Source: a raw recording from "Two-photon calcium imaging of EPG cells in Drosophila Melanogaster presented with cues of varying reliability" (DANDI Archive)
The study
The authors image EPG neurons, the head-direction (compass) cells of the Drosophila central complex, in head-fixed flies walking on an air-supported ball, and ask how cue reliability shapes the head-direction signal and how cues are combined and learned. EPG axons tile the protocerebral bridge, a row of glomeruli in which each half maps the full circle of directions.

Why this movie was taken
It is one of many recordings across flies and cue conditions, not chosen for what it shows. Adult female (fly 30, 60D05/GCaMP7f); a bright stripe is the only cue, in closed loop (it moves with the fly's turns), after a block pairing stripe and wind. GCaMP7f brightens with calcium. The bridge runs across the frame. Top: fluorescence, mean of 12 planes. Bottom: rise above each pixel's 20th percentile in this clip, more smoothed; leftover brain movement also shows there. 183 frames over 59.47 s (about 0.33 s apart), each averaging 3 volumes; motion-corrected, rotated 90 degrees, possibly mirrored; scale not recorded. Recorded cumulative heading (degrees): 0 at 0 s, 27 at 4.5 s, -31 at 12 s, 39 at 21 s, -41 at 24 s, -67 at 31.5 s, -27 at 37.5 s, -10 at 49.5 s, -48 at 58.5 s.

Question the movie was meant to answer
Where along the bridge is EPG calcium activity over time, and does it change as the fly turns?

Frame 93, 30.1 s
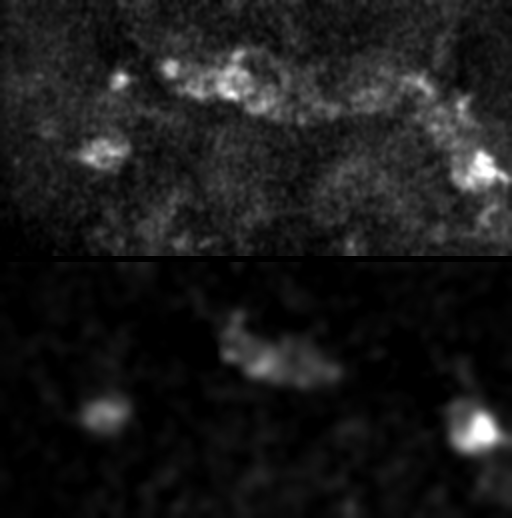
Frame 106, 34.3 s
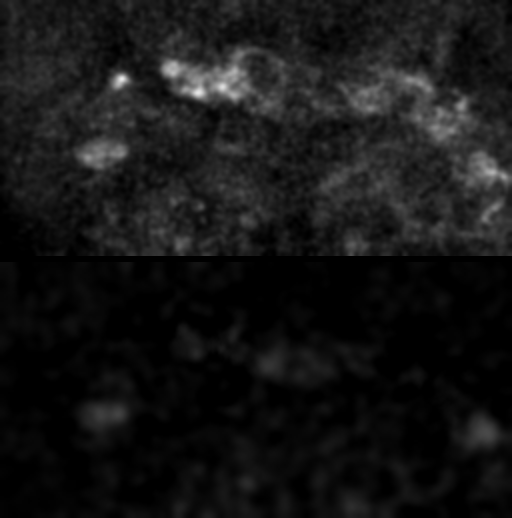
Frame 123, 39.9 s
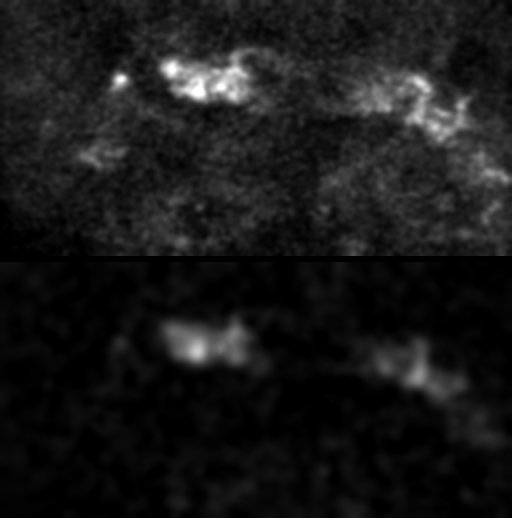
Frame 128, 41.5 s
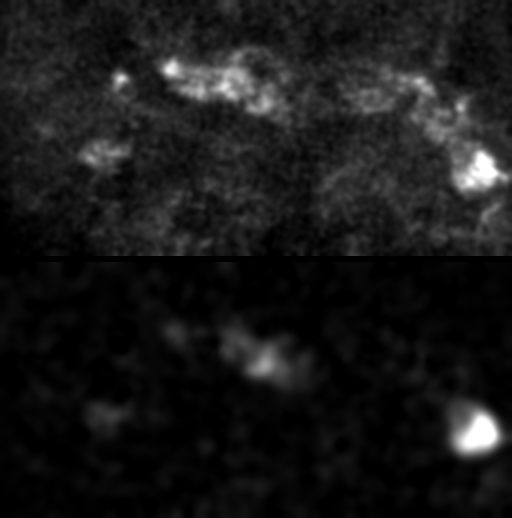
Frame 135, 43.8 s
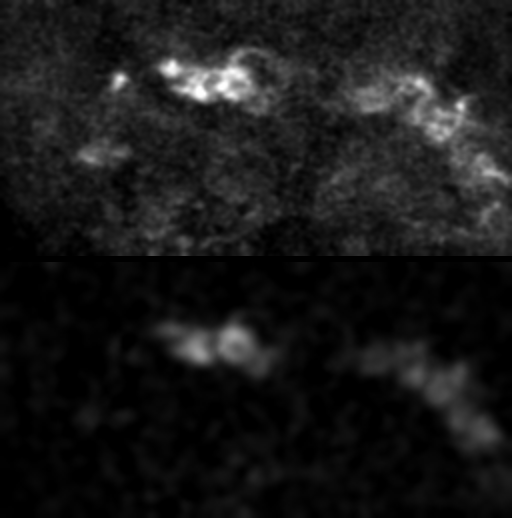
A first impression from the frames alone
The EPG bump collapses in place for over two seconds, with no rival peak, while a stripe is on and recorded heading is still. In the frames, strong calcium at the seam position (32.0 s) falls to near baseline by 34.3 to 35.6 s, and no other site takes over. Activity returns from about 36.6 s. Recorded heading is -49 to -48 degrees throughout and reaches -27 by 37.5 s. Other work links EPG bump size to rotational speed. A pause in movement is therefore the leading inference, but near-total loss with a bright cue present is larger than a modest gain change and may be a distinct low-drive state.

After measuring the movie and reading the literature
Fly compass signal fades during a turning pause
For about three seconds while a fly's recorded heading hardly changed, the glow of its brain's compass cells dropped to about a quarter of its usual rise above baseline without moving elsewhere; four of nine such constant-heading spells in six recordings show a fade this deep, so a pause in movement is a likely but untested cause.

The test that matters most cannot be run: ball speed in the forward and sideways axes is not supplied, so whether the fly stopped is unknown.

What is seen is clear. The compass bump, one copy in each half of the bridge, fades at about 33 s. Mean bridge rise falls from about 22 raw units to 5 by frame 111 and recovers within three frames after frame 112. Frames 104-113 are the only ones of 183 below half the median; the lowest is 0.23. No other site lights up.

This is calcium signal rather than lost focus, as far as the projection allows: a bright spot, the background and its texture hold steady, though single planes were not available. 'Collapse' is too strong. The lower panel's 20th percentile subtraction exaggerates the loss. In raw fluorescence the outer right glomerulus falls from 122 to 60 against a floor near 37, and the residue correlates 0.89 with the earlier bump. It dims in place. That does not generalise: the other fades give 0.58, 0.75 and -0.06.

Fades of this depth overlap 4 of 9 constant-heading runs, from three flies, in stripe and wind. Low frames are concentrated there: 33 of 50 in six movies, p = 0.0003, and 25 of 40 without this clip, p = 0.0017. Fly 43, nearly always at constant heading, brightens to about 2.5-2.8 times median around its one episode of turning.

Much speaks against a strict rule. Five of nine runs have no deep fade, two of them in this clip. Bridge rise correlates with heading change in only 3 of 6 clips, and not in this one. 17 of 50 low frames fall outside runs. In fly 37 the fall begins while heading is changing, and in the wind clip of fly 30 it begins before the run and recovers before recorded heading moves. Straight walking and sparse heading samples could explain this, but that is inference. I put a movement pause at about 0.65.

A movement link is known: Fisher et al. 2022 find that EPG amplitude correlates with rotational speed, partly through dopamine neurons ExR2, and Turner-Evans et al. 2017 report the same dependence earlier. The source paper says bump position is stable when the fly is not moving and excludes immobility from some measures; I found no report of amplitude at stops. What is left as new is a few single-trial examples of deep fades. A separate low-drive state is possible (about 0.1) but not needed. Interest is low.

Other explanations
(1) A distinct low-drive state separate from ordinary movement-related gain, about 0.12. For: deep fades in 4 of 9 runs and full or ordinary bump in others. Against: unrecorded straight walking may account for the exceptions; no measurement here separates a state from a gain. 
(2) Fluctuation of drive or arousal not tied to stopping, about 0.13. For: loose onset and recovery in two of four fades, 17 of 50 low frames outside runs. Against: enrichment in runs (p = 0.0003). 
(3) Imaging artefact (axial shift, laser dip, motion), about 0.03. Against: stable bright spot, background and texture in this clip. Small changes go the other way: background -2% in this clip, background -7% and texture correlation 0.797 to 0.764 in fly 37. Single planes not checked. 
(4) Display/baseline artefact as the full cause, about 0.03: percentile subtraction exaggerates the depth, but raw F falls too (122 to 60). 
(5) Cue position (stripe in an unfavourable place), about 0.04. Against: nearby headings (-41 to -48, 24-28.5 s) gave 1.12-1.39 of median in this clip, and fades occur in two wind clips. 
(6) Bump moving out of view: no rival peak in the visible bridge; the right edge is near the frame border, but the inner left copy fades too.

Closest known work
Nearest: PMC9729112 (Fisher et al. 2022, opened in passages). Same: EPG neurons, jGCaMP7f, closed-loop cue; bump amplitude correlates with rotational speed, 'confirming the findings of previous reports'; ExR2 silencing almost eliminates this. Differs: binned, z-scored averages; no deep fades within a stop described in the passages read. Left as new: only single-trial examples of deep, seconds-long fades, in 4 of 9 constant-heading runs. 
PMC5440168 (Turner-Evans et al. 2017, opened in passages): E-PG bump amplitude rises with rotational velocity, width does not; the lowest bin, 0-30 deg/s, combines standing and slow turning. It cites Seelig and Jayaraman 2015 for maintenance of E-PG bump position without visual and self-motion cues. 
PMC12321575 (source, opened): position stable when not moving; immobility excluded from some measures. 
Seelig and Jayaraman 2015, tried as PMC4704792 (not in the open collection): from memory it describes persistence of the bump in standing flies, possibly with weakening; a lead, not checked. 
PMC10881393 (opened in passages): excludes standing-still time points; no amplitude-at-stop result found.

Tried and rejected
Focus or motion artefact (bright spot, background, texture, shift). Projection and excerpting: the mean of 12 planes could hide an axial shift, but background and bright spot hold; averaging 3 volumes (0.33 s) cannot make a 3 s dip; the percentile baseline deepens it but raw F falls; the clips are 60 s stretches chosen for most turning, so stops are undersampled and run counts are not rates. Frame-to-frame texture jitter as a proxy for walking: 0.594 during the fade versus 0.589-0.611 elsewhere, uninformative. Correlation with 1.5 s heading change: null in 3 of 6 clips. In-place persistence as a rule: residual/pre-fade correlation 0.89 here but 0.58, 0.75 and -0.06 in the other fades. Fitted decay constants of 1.6-2.5 s are rough and unused. 'Ends as heading changes' as a rule: dropped, see timing in a check. Literature searches returned nothing closer.

